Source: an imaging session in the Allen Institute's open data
# Inhibitory cells of visual cortex register the changes that a mouse brakes for but does not report

By the usual score, this mouse did badly. Asked to lick whenever a picture changed, she did so in time on one change in five. Her legs gave a different account. She ran through most of the hour, and at about two thirds of the "missed" changes that she met at a run, she braked hard within a fraction of a second. The inhibitory neurons of her primary visual cortex followed the screen more faithfully still: they marked a braked miss about as clearly as a rewarded hit, and marked even the changes she ran through.

The same neurons held a second surprise. The pictures were, by the protocol, new that day. New pictures are reported to largely remove the slow climb that some inhibitory cells show when an expected picture fails to appear. Here that climb was present from the start in a large population, most of it near the cortical surface.

## The circuit and the experiment

Inhibitory neurons are a minority in cortex, but they control when and where the excitatory majority can fire. Other work divides them into a few families. Parvalbumin (PV) cells inhibit cell bodies quickly. Somatostatin (SST) cells inhibit dendrites. VIP cells mainly inhibit SST cells and so release excitatory neurons. Neurogliaform cells, common in the outermost layer 1, spread slow inhibition over the tips of dendrites.

In this four-month-old female, inhibitory cells of all families were targeted with the calcium indicator jGCaMP8s. A two-photon microscope followed 471 cell bodies in a column 400 µm wide, at eight depths from 30 to 300 µm, about 11 times a second. The recording does not reveal which family a cell belongs to, so any such assignment below is a guess. Activity is given as ΔF/F, the change in fluorescence as a percentage of the cell's baseline.

The head-fixed mouse stood on a wheel and watched one of eight natural images flash for 0.25 s every 0.75 s. The image repeated several times and then changed, and a lick within 0.75 s of the change earned water. Licking too early restarted the wait, as happened on 376 of 662 trials. In one hour there were 251 changes and 201 omissions, in which the screen stayed grey when a flash was due. Five minutes of grey screen came before and after the task, and a short film, shown ten times, ended the session. In this protocol the session is the first with an unfamiliar set of images, after training on another set.

## 1. The circuit marks changes whether or not a lick follows

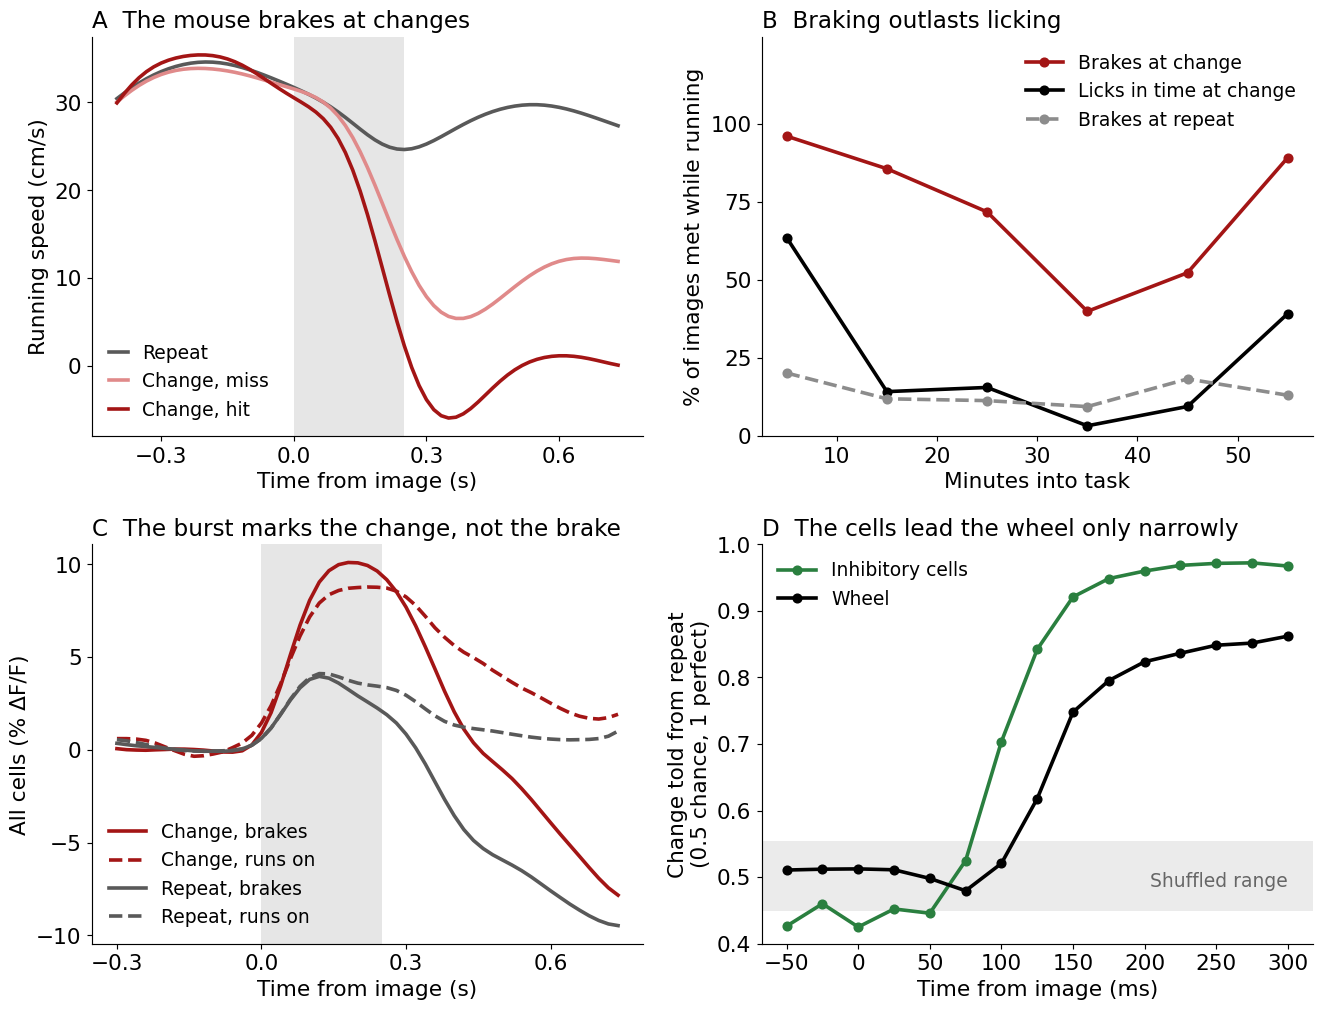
The mouse licked in time on 52 of 246 scored changes (21%). Her licks were slow, with a median delay of 0.65 s, and 51 of the misses drew a late lick within 1.5 s of the change. Braking, meaning a fall to under a quarter of running speed within half a second, was much quicker: speed had typically halved 0.2 s after the change (panel A; vertical grey bands mark images).

When running, she braked at all 39 hits, at 89 of 136 misses (65%), and at only 14% of repeated images. Late licks do not account for this. With no lick at all in the next three seconds, she still braked at 46% of changes against 8% of repeats. Braking did wane in mid-session, when timely licks nearly ceased, but it stayed well above its rate for repeats (panel B).

Nearly half the inhibitory cells, 223 of 471, responded more to a change than to the repeat just before it, and only 13 responded less. The surrounding mesh of inhibitory fibres carried the same signal, but 167 cells kept the preference with its light fully subtracted. The cells' joint activity between 50 and 140 ms after the image was enough to tell a change from a repeat. On a scale where 0.5 is chance and 1 is perfect, judged on held-out trials, it scored 0.95 for running hits and 0.94 for braked misses. It still scored 0.87 for the 33 changes that she ran straight through, and 0.80 for misses when she was slow or standing.

Most failures to earn water therefore probably arose after this stage of vision. The likeliest reading is that stopping is the first step of a learned stop-then-lick sequence, and that waning motivation removes the second step before the first. A reflex pause at anything new would look similar, and one session cannot separate the two.

## 2. A sensory burst comes first, and a movement-related fall follows

The burst at a change was not a by-product of braking (panel C). Averaged over all cells, it measured 9.1% ΔF/F when the mouse braked and 8.4% when she ran on. A repeat gave 2.9% when she braked by mistake and 3.7% when she ran on. Those mistaken brakes carried almost none of the early change pattern, scoring 0.55. She eased off in rhythm ahead of flashes generally, but more sharply before these, so they look more like guesses than false perceptions.

The cells began to respond about 40–50 ms after an image appeared. They distinguished change from repeat by 100 ms (score 0.70) and did so well by 150 ms (0.92). The wheel began to distinguish them only about 40 ms later (panel D). The order is right for cortex to trigger the brake, but the margin is narrow, and a parallel route through the midbrain remains possible.

What braking did cause, or at least accompany, was a broad fall in activity. Over 291 stops, 412 cells (87%) became less active and 22 became more active, with a mean fall of 10.6% ΔF/F. The brain shifts when a mouse brakes, which could dim cells artificially. However, the fall was still 7.6% at 43 stops with little sign of sideways shift, and licking while standing brought no reliable fall. At 35 gentler stops on the grey screen it was only 4%. Running is known to raise the activity of PV, SST and VIP cells alike during visual stimulation (Pakan and colleagues, 2016, eLife). A braked change thus brought a burst of inhibitory activity and then a withdrawal of it, probably as the drive from running was lost.

## 3. Cells near the surface climb during gaps, even among new images

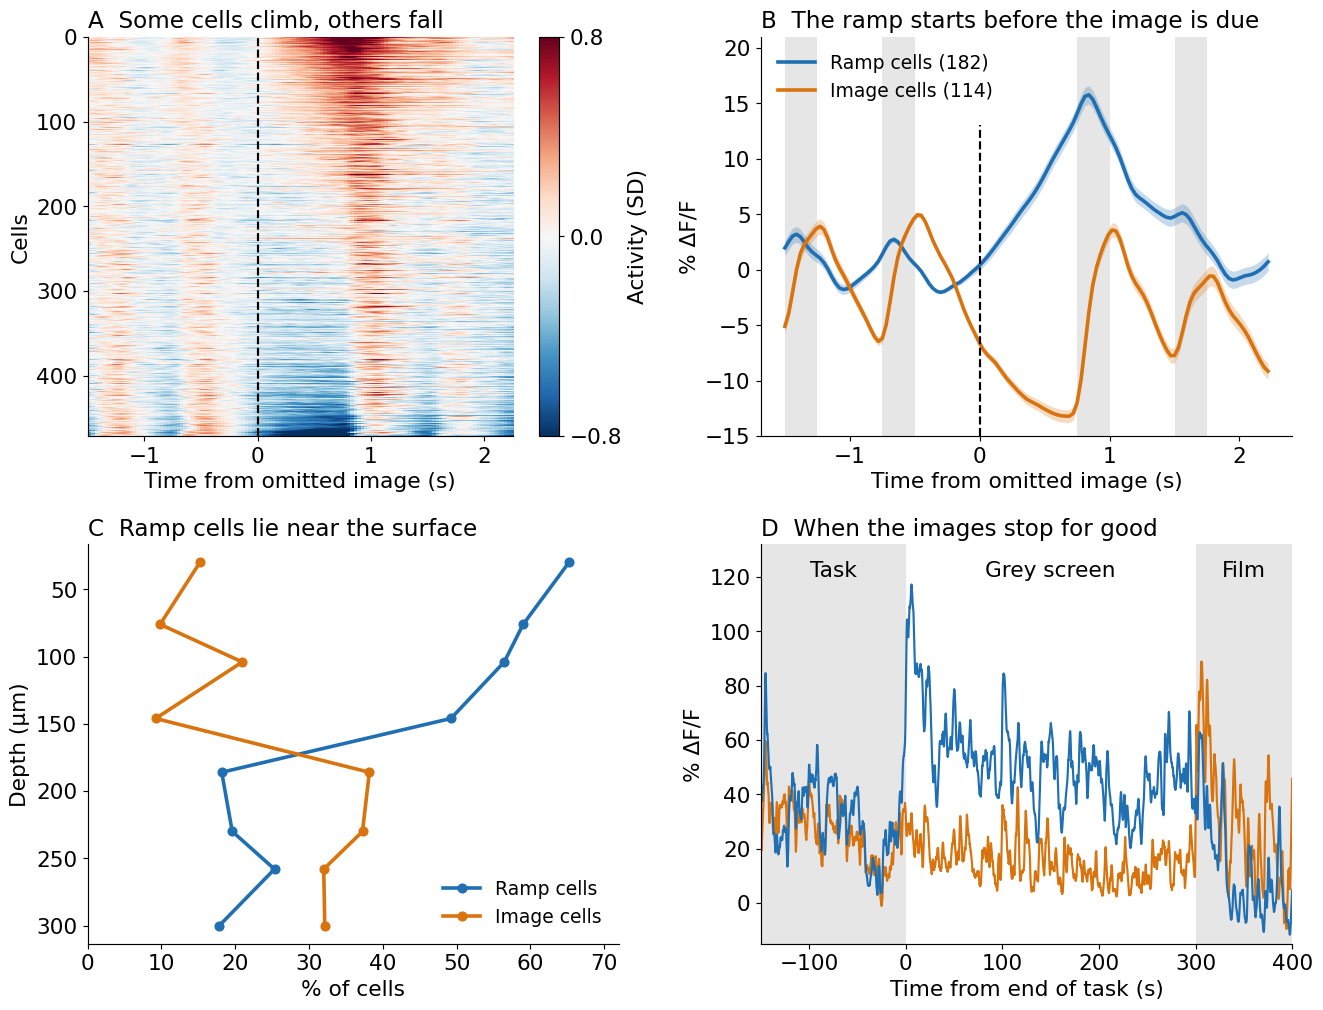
An omission pulled the population in opposite directions (panels A and B). In 182 cells (39%), here called ramp cells, activity climbed throughout the gap, gaining 12% ΔF/F on average before the next image. Another 114 (24%), here called image cells, rose with each flash and sank when it was missing. The two groups are the ends of a continuum, but a cell's place on it was stable: responses to alternate omissions correlated at 0.96 across cells.

Depth predicted that place (panel C). Ramp cells made up 57% of cells above 150 µm and 21% below, reaching 65% in layer 1 at 30 µm. The step is abrupt, but it falls where the microscope's two beams divide the depths, so its sharpness is uncertain. Image cells made up 14% above and 35% below. They were broadly tuned, with 77% responding to at least seven of the eight images, as expected of cells that pool many excitatory neighbours.

The ramp was larger during running, at 16% ΔF/F, but it reached 9% in the 19 omissions during which the mouse stood still. It also belonged to the cell bodies, since the surrounding fibres rose only a fifth as much.

Garrett and colleagues (2020, eLife) found that VIP cells ramp during omissions of familiar images but show little activity during omissions of novel ones. Here the ramp was already about 9% ΔF/F in the first ten minutes, and it grew to about 16% in the last ten. With running allowed for, it gained roughly 1% ΔF/F every ten minutes even before the mouse's late return to licking, although omissions met at a run showed no clear trend on their own until then. Growing familiarity could explain this, as could a drift in arousal.

Why was there a ramp so early? One guess is that many of these cells are not VIP cells, since their abundance in layer 1 points to neurogliaform cells and their relatives. Another is that this sensitive indicator reveals a ramp too weak for earlier ones. The ramp might also be larger still with familiar images, a comparison this session lacks.

## 4. The ramp behaves more like a release than an alarm

A cell that signals a violated prediction should react once the image is overdue. Ramp cells did not wait. They were already climbing at 8% ΔF/F per second before the image was due, and the slope steepened gradually to 21% per second late in the gap. The cells that climbed most in ordinary half-second gaps also climbed most in omissions (correlation 0.85). An ordinary flash gave them a small lift and then, from about 150 ms, pushed them below the course they took when it was omitted.

The two groups therefore act in a fixed order. Image cells rise first, ramp cells are pressed down about 100 ms later, and ramp cells recover as image cells fade. Inhibition of ramp cells by image cells would produce this order and would fit the known mutual inhibition of SST and VIP cells, although no connection was measured here. Electrical recordings in this task likewise show firing that ramps through omissions without interruption (Nitzan and Buzsáki, 2025, Science Advances).

The end of the task supplied one very long omission (panel D). Ramp cells had already drifted up to about 60% ΔF/F during the last few flashes. Within 1.5 s of the first missing image they reached 106%, with no increase in running. About two thirds of that rise came within the span of an ordinary omission, so the climb soon levelled off, but it was slow to subside. The next ten seconds were their most active of the whole recording, and they still averaged 59% half a minute to a minute later, against 38% over the task's last five minutes. The film then suppressed them: during running they fell from 52% on the grey screen to 18%, while image cells rose from 17% to 38%.

Release may not be the whole explanation. On the same grey screen before the task, ramp cells averaged only 20% during running, or 29% against a fixed baseline. Image cells were also lower then, at 7%, so whatever built up over the hour was not peculiar to ramp cells. The task ended only once, so arousal, a rebound from long suppression and slow drift in fluorescence cannot be told apart.

## 5. Image cells carry traces of the last second and the last few minutes

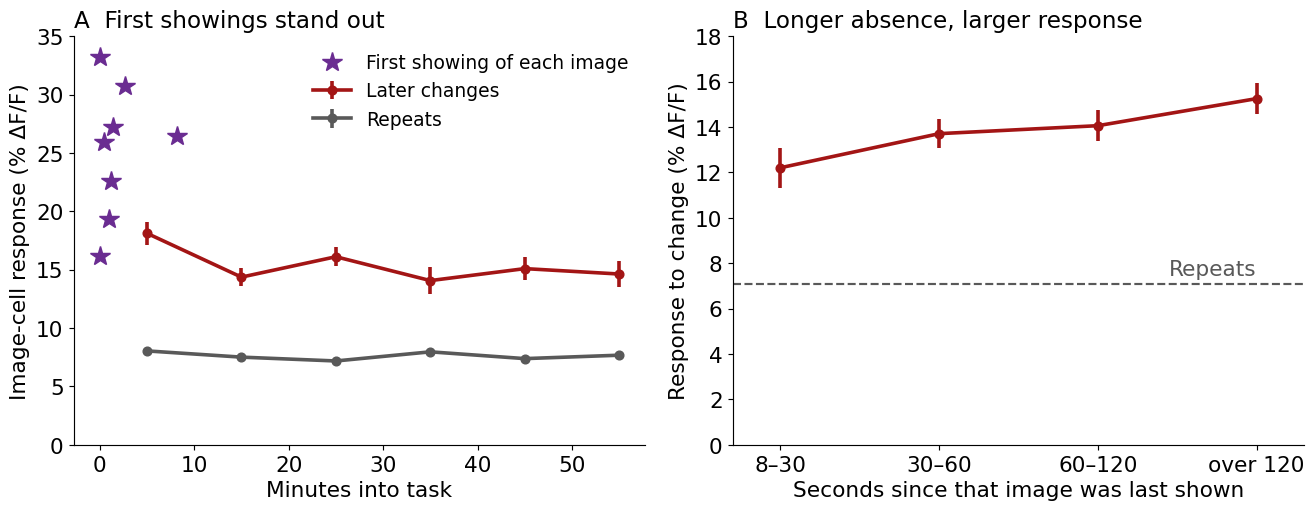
Image cells rose by 14% ΔF/F at a change and by 7% at a repeat. Part of that gap reflects calcium still fading from the previous flash, and allowing for it, a change drove them about 1.6 times as strongly as a repeat. One exposure removed most of the advantage. In 22 changes where the mouse kept running, about four fifths of the extra drive was gone by the next flash.

One omitted flash restored some of it, so that the returning image drove these cells about 1.2 times as strongly as an ordinary repeat. The mouse often treated that return as a change. She braked at 45 of 99 such images, against 14% of ordinary repeats, and at only 6% of the omissions themselves. This is the error expected if change is detected through synapses that tire with use and recover with rest, as Hu and colleagues proposed for this task (2021, PLoS Computational Biology).

A slower trace lay beneath the fast one (panel B). A change to an image seen within the last 30 s evoked 12.2% ΔF/F, whereas a change to one absent for over two minutes evoked 15.3%. The difference held after allowing for the image, the one before it, running speed and time in the session. Other pictures filled these intervals, so the trace is specific to an image and survives interference.

The very first showing of each image tended to evoke the most, 25% on average, against 18% when it next came round (panel A). Seven of the eight images showed this drop, though the largest came from the task's opening flash, which followed five minutes of grey. After ten minutes, responses to changes during running had settled near 15%. Responses to repeats stayed at 7–8% all hour, which argues against fading of the indicator, although early excitement could contribute. These broadly tuned cells probably inherit such image-specific traces from their excitatory inputs.

## 6. The cells' signals are slow at the surface and quick at depth

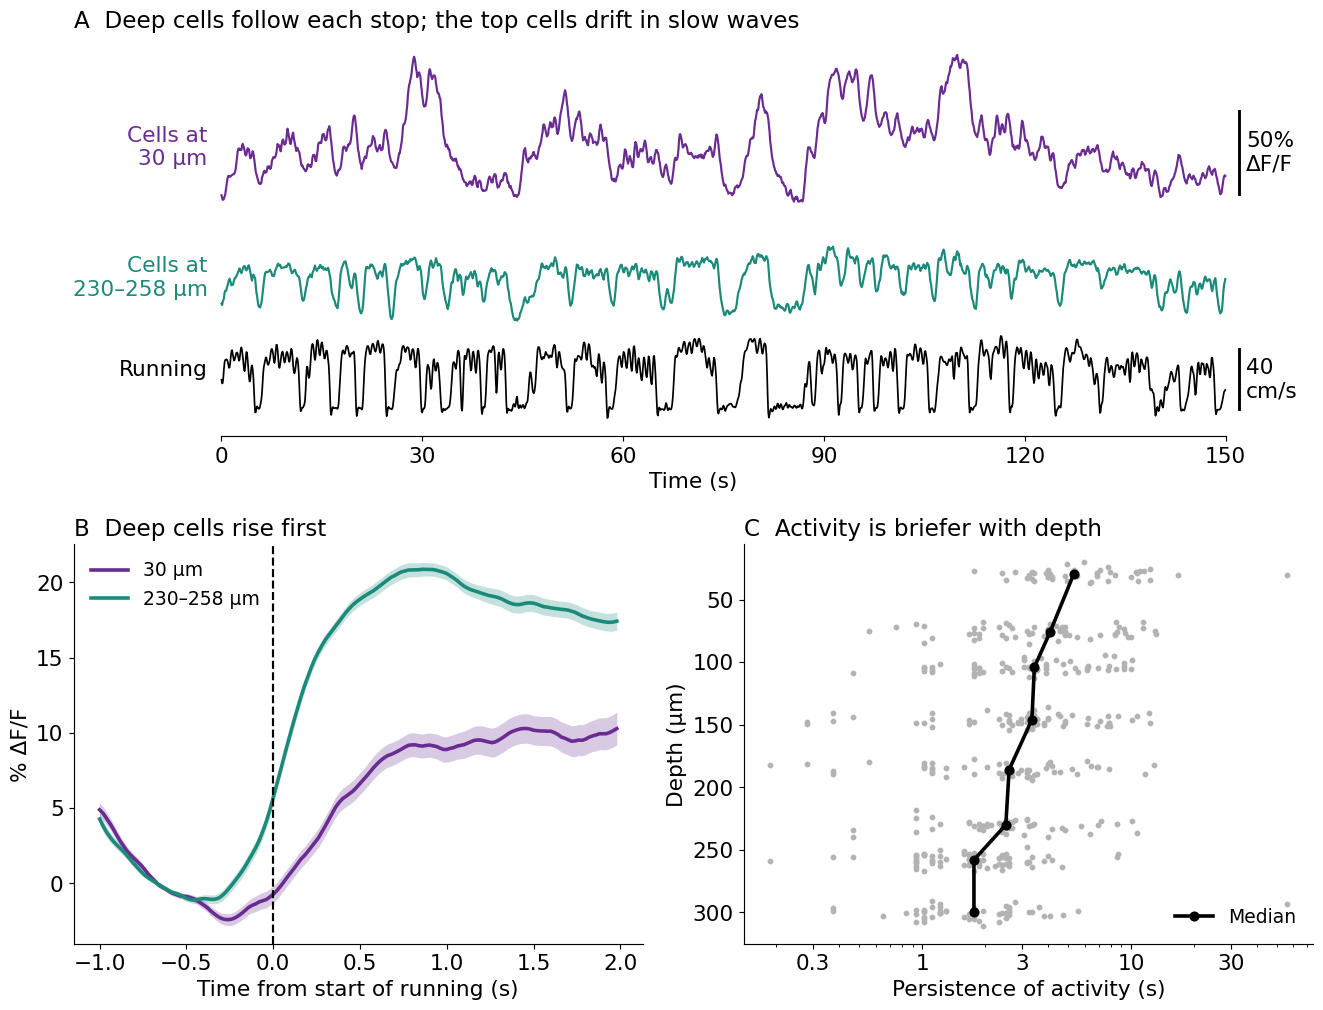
The mouse's stop-and-go running exposed a difference in tempo. Cells at 230–258 µm traced nearly every stop and start, whereas layer 1 cells moved in waves that spanned several bouts (panel A). When running began, the deeper cells reached half their rise in 0.12 s and the layer 1 cells in 0.38 s (panel B). Layer 1 cells were often still sinking from the previous stop, and after longer rests their lag shrank to 0.1–0.2 s. The typical cell's correlation with speed was 0.38 in the deeper group and 0.11 in layer 1. The deepest and noisiest cells, at 300 µm, broke this trend with a correlation of 0.14.

Persistence, the time over which a cell's activity loses half its resemblance to itself, shortened steadily with depth (panel C). Its median was 5.3 s at 30 µm, about 3.4 s at 104–146 µm and 1.8 s at 258–300 µm. The gradient appeared in both halves of the hour, within ramp cells and within image cells, and among cells of similar signal quality. With running, image responses and slow drift taken out, it was still about twofold. The surrounding fibres stayed near 0.9 s at all but the deepest level, so the slowness belongs to the cell bodies.

A plausible cause is a changing mix of families, with fast PV cells more common at depth and cells governed by slow neuromodulators more common at the top. Layer 1 interneurons are known to impose prolonged inhibition on the tips of excitatory dendrites (Abs and colleagues, 2018, Neuron). Families also differ in how they clear calcium, however, and the gradient was much weaker in a rough estimate of firing, so much of it may lie in calcium handling.

The slow activity may matter for behaviour. At matched speed and time in the session, ramp cells were 4–8% ΔF/F more active before changes that drew a brake than before changes the mouse ran through. They showed no such difference before mistaken brakes. That would suit a state of sharper attention, but the evidence is marginal, resting on 33 run-through changes and on how the match is made.

## 7. Almost no cell stays out

Only 12 of the 471 cells (2.5%) showed no reliable response to any image, change or omission, or 29 (6%) with the fibres' light fully subtracted. Most of the 12 followed the film, as did 66% of all cells, and the rest still varied with running. Across the population, 80% of cells were reliably more active at higher speeds and 5% were less active.

There was thus no sign of a reserve of inhibitory cells untouched by the task. Many responses were small and emerged only over thousands of flashes, and a wholly silent cell could have escaped detection. Even so, such wide participation fits the dense local input that inhibitory cells are known to receive.

## What this session supports

In this one mouse, inhibitory activity alternated between two overlapping populations. Deeper, quicker cells followed the images and the legs, and responded most to pictures they had not met lately. Shallower, slower cells rose whenever the pictures paused. The circuit's signal of change was far more dependable than the lick used to score it. The cell families involved, the connections between them and any causal role in braking remain inferences, and without a measure of pupil size, arousal is only partly accounted for.

